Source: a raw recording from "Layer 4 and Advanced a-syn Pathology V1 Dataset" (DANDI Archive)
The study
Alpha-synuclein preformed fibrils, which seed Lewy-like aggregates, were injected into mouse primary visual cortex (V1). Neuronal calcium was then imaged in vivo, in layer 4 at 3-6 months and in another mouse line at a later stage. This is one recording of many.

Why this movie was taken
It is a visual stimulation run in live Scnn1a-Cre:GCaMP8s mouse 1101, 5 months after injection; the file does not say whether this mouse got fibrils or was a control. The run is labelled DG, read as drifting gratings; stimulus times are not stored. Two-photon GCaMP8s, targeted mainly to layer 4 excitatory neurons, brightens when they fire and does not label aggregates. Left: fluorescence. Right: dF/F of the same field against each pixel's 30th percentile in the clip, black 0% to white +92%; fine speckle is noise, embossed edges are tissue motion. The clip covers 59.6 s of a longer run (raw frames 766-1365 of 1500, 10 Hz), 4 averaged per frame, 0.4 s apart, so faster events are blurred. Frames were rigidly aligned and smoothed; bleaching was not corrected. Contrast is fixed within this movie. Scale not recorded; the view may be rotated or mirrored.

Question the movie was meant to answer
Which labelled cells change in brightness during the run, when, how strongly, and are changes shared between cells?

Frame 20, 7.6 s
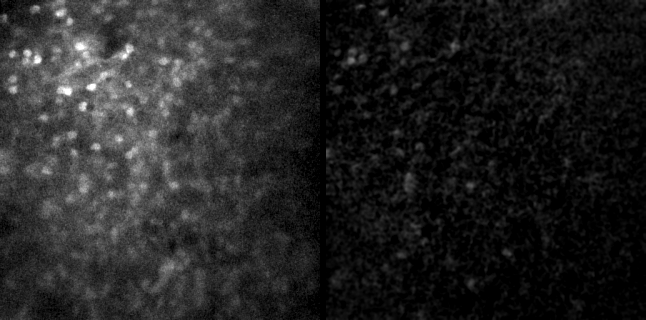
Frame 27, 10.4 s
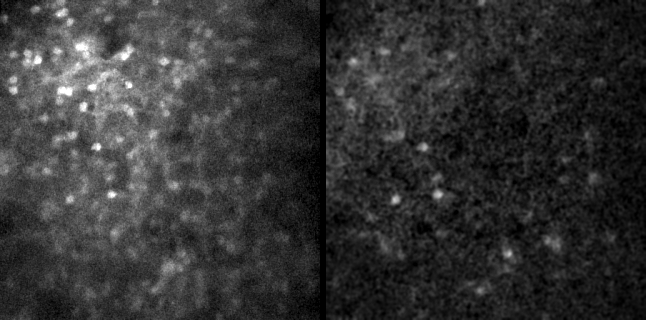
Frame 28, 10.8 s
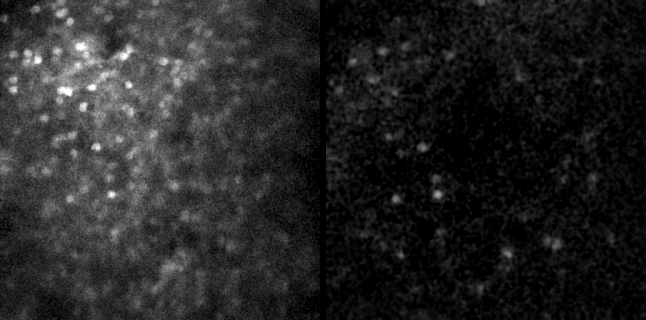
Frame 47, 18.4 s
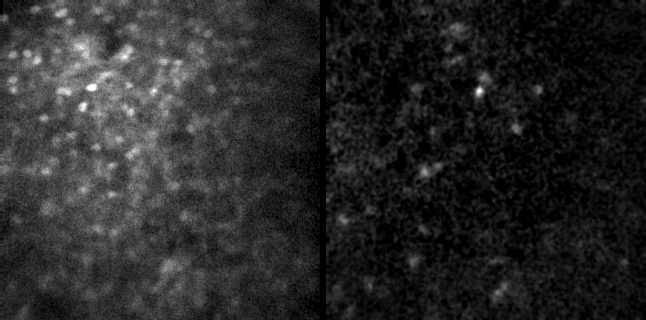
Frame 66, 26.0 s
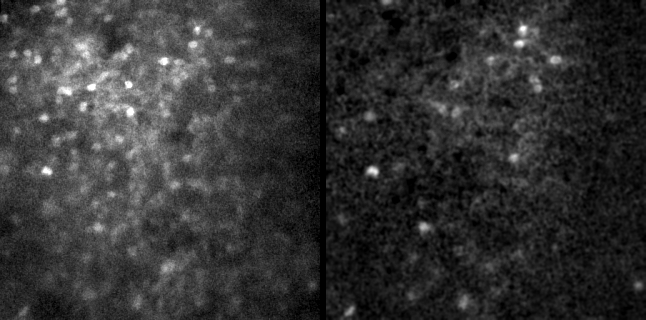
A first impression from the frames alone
Somatic group onsets cluster at one phase of the suspected 4 s cycle, perhaps every 8 s. Seen in frames and notes: abrupt recruitments fall near 2.4, 10.0-10.4, 18.4, 26.0, 50.4, 54.4 and 58.4 s, all about 2.0-2.4 s into a 4 s cycle, and many near 8 s spacing. Field-wide lows at 5.2, 13.2, 25.2, 37.2, 45.2, 49.2 and 57.2 s share a phase of about 1.2 s. Inference: the cycle noted for diffuse signal may also gate somatic recruitment, with onset shortly after the trough; 8 s could be a grating-plus-blank period. Exceptions are clear (21.6, 28.4, 32.0, 36.8, about 41 and 44.8 s; nothing comparable near 34 s), and the times were picked after the fact.

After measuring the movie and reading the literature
A four-second stimulus rhythm, not proven eight-second recruitment
Background brightness in this mouse's visual cortex rises and falls every 4 seconds, in step with five other recordings and so probably with the visual stimulus, but the cell bursts in this clip do not reliably keep to that beat, and the suggested 8-second rhythm is no stronger than chance once all periods are searched.

The tests this finding needs most cannot be run: stimulus times, a blank-screen run, 10 Hz data and the rest of the run are not available. The somatic tests that could be run came out against it.

Layer 4 cells in this clip do fire in groups: 394 upward steps in 200 blindly picked regions are far more clustered than independent cells would give (Fano 3.21 against about 1). Bursts at 10, 26 and 50.4 s named by the reader are among the largest, but so are 36.8, 43.2 and 32.0 s, which break the rule. Somatic onsets show no common 4 s phase (R=0.04, p=0.57-0.81), nor do they follow the phase set by other movies (p=0.63). Locking of a fifth of events would have been found in 85% of trials; weaker locking could be missed. Eight-second grouping looks significant if that period alone is tested (p about 0.01-0.05), but not after a period scan (p=0.79), not with bursts counted once (p 0.11-0.24), and in 0 of 5 other movies (pooled p 0.55-0.92).

The underlying cycle is real. The clips start at different raw frames, so a protocol started with each run should align them in run time and not in clip time. In 6 of 6 movies from four mice the diffuse signal has a 4.00 s component rising at 3.09-3.68 s of run time (R=0.96, against 0.48 in clip time), which also rules out frame averaging or video coding locked to the clip. Five of six are significant alone; this movie is not (p=0.09), but it has the phase predicted by the others (p=0.023). Its trough falls about 1.0-1.4 s into the clip's cycle, as the reader said, although two of seven listed lows were not lows.

Is it tissue activity? A uniform laser gain leaves a 4 s spatial pattern in 6 of 6 movies, and a uniform light offset leaves one in 5 of 6. Against this, three movies carry a significant positive offset, one of them (mouse 1159) most of its amplitude, so some monitor light cannot be excluded there. Lateral shift at 4 s is below 0.07 px; z shift was not measured.

The best reading, inferred, is a 4 s grating sequence driving neuropil, with sparse somatic bursts in this clip loosely tied to it or not at all. More reliable neuropil than somatic responses to gratings are published (PMC5519560). No source paper was found and the record has no timing or treatment, so nothing here bears on fibrils. What remains is a recovered period and phase for these six recordings.

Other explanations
1) True 8 s grating-plus-blank period. For: single-period p about 0.01-0.05 in several settings. Against: scan-corrected p=0.79, 0 of 5 other movies, pooled p8 0.55-0.92, slots 34 and 42 s nearly empty. 3%.
2) Tuned groups preferring some 4 s windows of the direction sequence, imitating 8 s. For: clock is real; different cells light up in different bursts. Against: somatic onsets not phased at 4 s here; order unknown, untestable. 25%.
3) Chance from a few spontaneous or state-related bursts (36.8, 43.2, 32.0 s lie off phase; p 0.11-0.24). 68%.
4) Monitor light leak as source of the clock. For: added offset is significant in 3 of 6 movies, fraction of amplitude 0.14, 0.42 and 0.86; out-of-focus tissue could also give this. Against: offset is not positive in main (-2.89 to -0.55) nor different from zero in two others; spatial residual in 5 of 6. 6%; cannot be excluded for mouse 1159.
5) Periodic laser gain. Against: uniform gain leaves a 4 s spatial residual in 6 of 6. 3%.
6) Motion. Against: 4 s in-plane shift below 0.07 px, inconsistent phase. Frame-to-reference correlation does fall at main-movie bursts (r=-0.40); z shift not measured. 2%.
7) Codec or 4-frame averaging (4 s = 10 output frames). Against: phases align in raw-run time, not clip time, with starts at different points modulo 40 raw frames. Fine-noise 4 s power is high in 2 of 6 movies (13x, 14x), unexplained, 1.6x in main. 1%.
8) Fibril effect: no treatment labels, untestable. 1%.

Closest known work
Nearest: PMC5519560 (opened at keyword passages): neuropil responses to drifting gratings in mouse V1 layer 2/3, more reliable than neighbouring cells. Same: diffuse signal follows the stimulus better than somata. Differs: layer 2/3, OGB/GCaMP6s, 0.5-0.6 s grating and 1.5 s gray, known timing, no synuclein. Left as new: only this dataset's clock period and phase, not a biological finding.
PMC6971207 (opened at keyword passages): Scnn1a layer 4, GCaMP6f; somatic and neuropil responses to gratings change in opposite directions with familiarity. Same: cell type, soma against neuropil. Differs: one-photon endoscopy, phase-reversing stimulus.
PMC8643497 (opened at keyword passages): cortical activity nine months after striatal synuclein seeding. Same: seeding. Differs: the passages returned show no V1 grating stimulation.
PMC7092962 (abstract only): visually responsive fraction nearly doubles from superficial layer 2 to layer 4, unlike the absent somatic 4 s locking here.

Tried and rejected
Strict single-frame onset detector: 102 events in main, 20 in the poorest movie, too sparse. Pooled somatic up-steps: best 4.04 s, but scan-wide p is 0.007 at the lowest threshold, 0.04-0.16 at the middle one, 0.30 in a continuous measure and 0.7-0.9 at high thresholds, so only suggestive. Population-vector distance: no 4 s peak. Window variance by offset: peaks at 2.4 s in main but has no null, not used. Raw traces: R4 about 0.16-0.26 with block p 0.15-0.82, contaminated by the diffuse signal. Somatic down-steps pool at 3.98 s (0 of 400 surrogates), but subtracting a cycling neuropil could contribute, and they are absent in main (own p=0.61). Brightness-bin scaling alone cannot separate neural signal from laser gain, so the uniform-gain and uniform-offset tests were added. Not runnable: 10 Hz deconvolution, full 1500-frame run, stimulus logs, blank-screen run.

